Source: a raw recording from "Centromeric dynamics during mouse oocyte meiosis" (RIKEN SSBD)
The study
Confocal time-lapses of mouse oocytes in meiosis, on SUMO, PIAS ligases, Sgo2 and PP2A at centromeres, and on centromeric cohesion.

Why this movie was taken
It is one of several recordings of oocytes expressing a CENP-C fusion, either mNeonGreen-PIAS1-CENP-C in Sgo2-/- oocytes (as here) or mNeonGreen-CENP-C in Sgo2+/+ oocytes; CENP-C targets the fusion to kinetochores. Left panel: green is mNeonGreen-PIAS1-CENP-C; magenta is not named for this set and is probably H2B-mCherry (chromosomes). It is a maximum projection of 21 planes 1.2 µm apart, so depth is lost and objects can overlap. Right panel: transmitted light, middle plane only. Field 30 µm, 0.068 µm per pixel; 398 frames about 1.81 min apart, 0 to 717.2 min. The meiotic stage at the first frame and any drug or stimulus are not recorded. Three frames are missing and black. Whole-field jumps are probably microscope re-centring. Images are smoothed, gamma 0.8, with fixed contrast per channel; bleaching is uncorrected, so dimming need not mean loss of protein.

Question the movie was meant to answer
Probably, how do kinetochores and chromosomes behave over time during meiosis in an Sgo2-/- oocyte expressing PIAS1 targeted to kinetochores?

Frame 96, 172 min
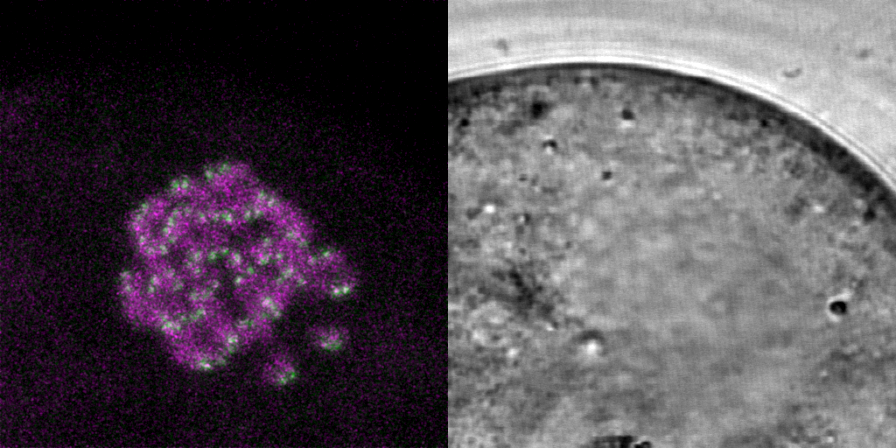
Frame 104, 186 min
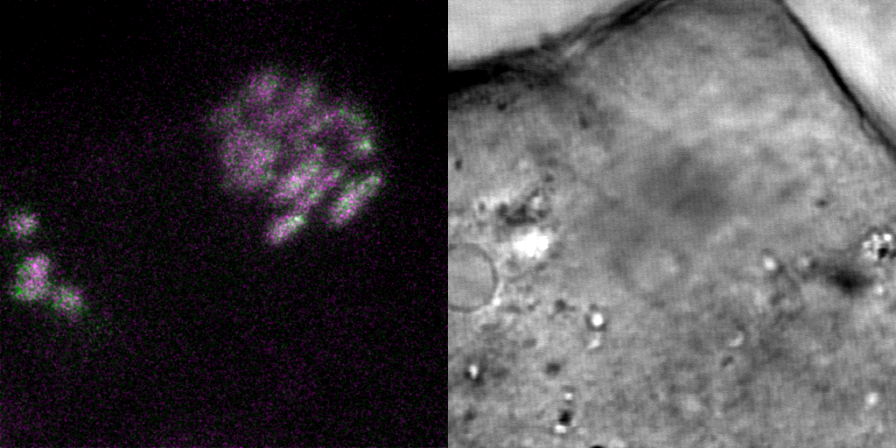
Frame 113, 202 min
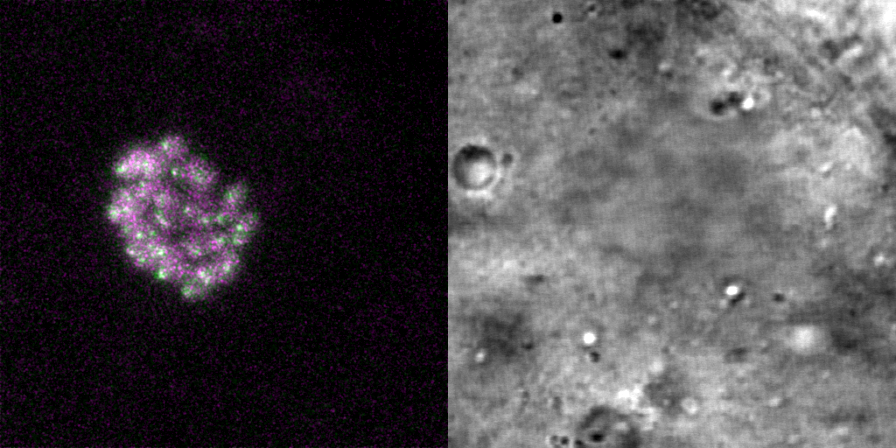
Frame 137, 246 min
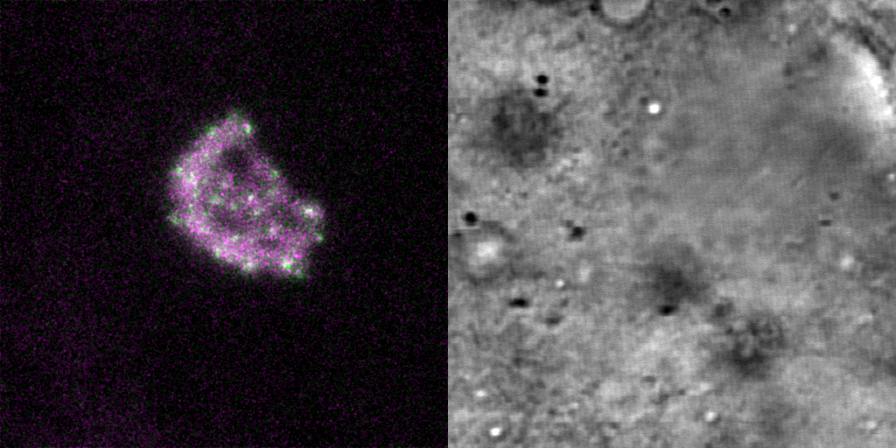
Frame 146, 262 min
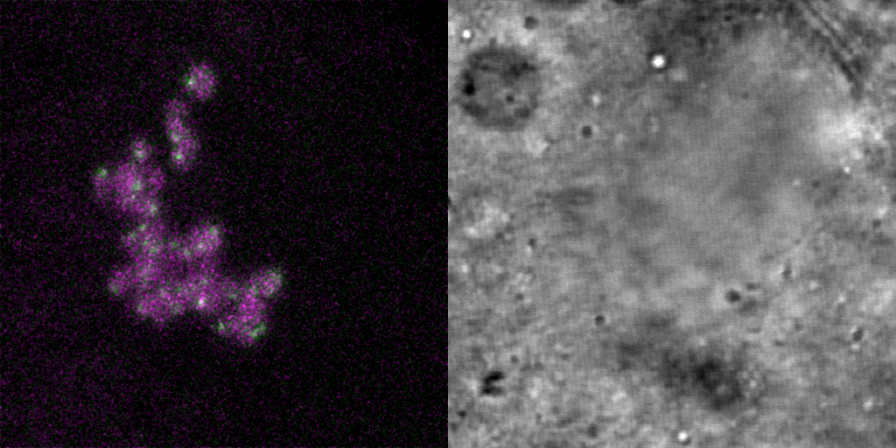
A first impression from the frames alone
PIAS1-CENP-C appears to spread along whole chromosomes from anaphase I through interkinesis, then leave the arms as prometaphase II begins. Seen: until 172 min the fusion is mostly discrete kinetochore foci on chromatin with little arm signal. At 184 to 246 min the chromosome bodies carry clear fusion signal along their length as well as foci. This includes separate rods at 184 min, so crowding is not the whole explanation. By 262 min the arms again look almost free of it. The notes do not mention this. Inference: low Cdk1 between the divisions may let the fusion bind chromatin through the PIAS1 SAP domain or CENP-C DNA/nucleosome contacts, and rising Cdk1 would reverse it. Loss falls in the same window as the abrupt loosening of the chromosomes, so it could serve as a marker of interkinesis and would put a SUMO ligase on the arms. Alternatives are projection of many blurred foci, tighter chromatin packing, motion between channels, or depth changes.

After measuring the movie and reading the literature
Centromere reporter coats whole chromosomes between meiotic divisions
In all five filmed mouse eggs that divided, a fluorescent protein built on the centromere protein CENP-C gathered along whole chromosomes within minutes of the first division starting, stayed for about 65 to 90 minutes, and then left the arms; one of the five lacked the attached PIAS1 enzyme, so PIAS1 is not needed.

The cause is untested: there is no tag-only film, mutant, kinase reporter or inhibitor, SUMO stain or single-plane stack here. What follows is a localisation result.

While the oocyte is in meiosis I the fusion marks kinetochores as sharp dots, with weak signal on the rest of the chromosome. At about 175 min, as homologs part, whole chromosomes fill with green. Arm green relative to the chromosome dye climbs from 0.26-0.28 to about 0.7, stays high through the compact stage between divisions, and returns to about 0.33.

It is seen in 5 of 5 oocytes that enter anaphase, 2.5 to 4.1 fold, starting within about 0-4 min of the chromosome sets spreading and lasting 65-89 min. It is absent in the one oocyte that stays in meiosis I. Four of the five carry PIAS1-CENP-C without Sgo2; the fifth carries plain CENP-C with Sgo2. PIAS1 and loss of Sgo2 are therefore not required, but this rests on one dividing control.

Could projection have made it? Probably not as the main cause. It appears in isolated bodies and in chromatin away from any focus, rises while sets spread, and in L3 nearly halves while the outline is steady. Some cells lack isolated bodies at one stage, and depth overlap may inflate the size.

'Spread' is uncertain. Total green on chromosomes rises by about 40% in L4 and doubles in the CENP-C oocyte, which favours recruitment from the cytoplasm; but foci contrast dips in L4 and L8, the cytoplasmic dip is small and not sustained, and L8 is cut by the frame edge. Loss of arm signal leads loosening by 4-13 min at the midpoint in 4 of 4 PIAS1 oocytes, but not clearly in the CENP-C oocyte, where expansion starts first. It is not a general advance marker.

The likely responsible part is CENP-C, and relief of M-phase phosphorylation a reasonable switch; both are inference. The nearest opened precedent is Repo-Man, which moves from cytoplasm to bulk chromatin at anaphase onset and on CDK inhibition. Ectopic CENP-C is known in fly oocytes and CENP-A-overexpressing cells, driven there by CENP-A or CID. What is left as new is a reversible whole-chromosome CENP-C fusion between meiosis I and II in mouse oocytes. The source paper could not be opened, so its silence is not established.

The practical point: in these oocytes a CENP-C-targeted enzyme was not confined to kinetochores during late anaphase I and interkinesis. Whether endogenous CENP-C behaves so, and whether it matters for SUMO or cohesion, is open.

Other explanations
1. PIAS1 SAP-domain binding or a Sgo2-/- effect as the main cause: plain CENP-C in Sgo2+/+ does it (1 of 1 dividing). A contribution cannot be tested (one control, different session and scaling). 0.05.

2. Projection, overlap of blurred foci, or compaction: seen in isolated bodies and away from foci; G/R rises as sets spread (L3 hull 137 to 342 um2, G/R 0.24 to 0.66) and falls 0.70 to 0.38 with hull steady at 89-116 um2 (frames 149-166). Against this rebuttal: isolated bodies are missing for L3 before and L2 during, few in the CENP-C control before (n=2), and depth overlap cannot be seen. 0.05 as main cause; it may inflate the size.

3. Magenta bleed-through, gain or display change: contrast fixed per movie; a bleed-through would hold G/R constant; no rise in the undivided oocyte (n=1). 0.02.

4. Depth or focus: unlikely to give 2.5-4.1 fold at the same stage in 5 of 5. 0.02.

5. New CENP-C/CENP-A loading as in telophase/G1: would be centromeric and lasting; this is arm-wide and reverses in 5 of 5. 0.03.

6. mNeonGreen or any such tagged protein entering anaphase chromatin: no tag-only film, not excluded. 0.12.

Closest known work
Nearest opened: PMC3480639 (passages). Repo-Man disperses in the cytoplasm in early mitosis, moves abruptly to bulk chromatin at anaphase onset, and does so on CDK inhibition. Same: timing, bulk chromatin. Differs: another protein, somatic mitosis. Left as new: a CENP-C fusion doing this in mammalian oocytes, and its reversal before meiosis II.

PMC10721191 (passages opened): fly oocytes; excess CID on meiotic chromatin appears to recruit CENP-C there. Differs: needs ectopic CID, at metaphase I, no reversal described.

PMC4236741 (abstract only; not opened): CENP-C ectopically on chromosomes of CENP-A-overexpressing cells. Differs: CENP-A driven.

PMC3093364 (opened, only the abstract passage returned): centromeric CENP-C in fly mitosis; no arm pool in that passage.

PMC10172491 (passages opened): SUMO at centromeres; nothing on this in those passages.

PMC7617652 (passages opened): human oocytes, CENP-C as a centromere marker; interkinesis arms not mentioned in those passages.

PMC8013787 (opened): no relevant passage returned.

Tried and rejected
Dropped after re-measuring: the claim that arm loss precedes or accompanies loosening in all five (false order in the plain CENP-C oocyte); net recruitment from cytoplasm as shown (now likely, not shown, because foci contrast dips, cytoplasm recovers, and L8 is cut by the frame edge).

Also rejected: total green over the whole run (sets leave the field); segmentations above 40,000 pixels, which are empty fields. A check returned nothing and was replaced by 20 and 21; the truncated isolated-body printout in 21 was replaced by 38. 3-frame movies not opened. PMC2064334 (cyclin B1/Emi2) could not be opened, so timing of Cdk1 recovery is not checked.

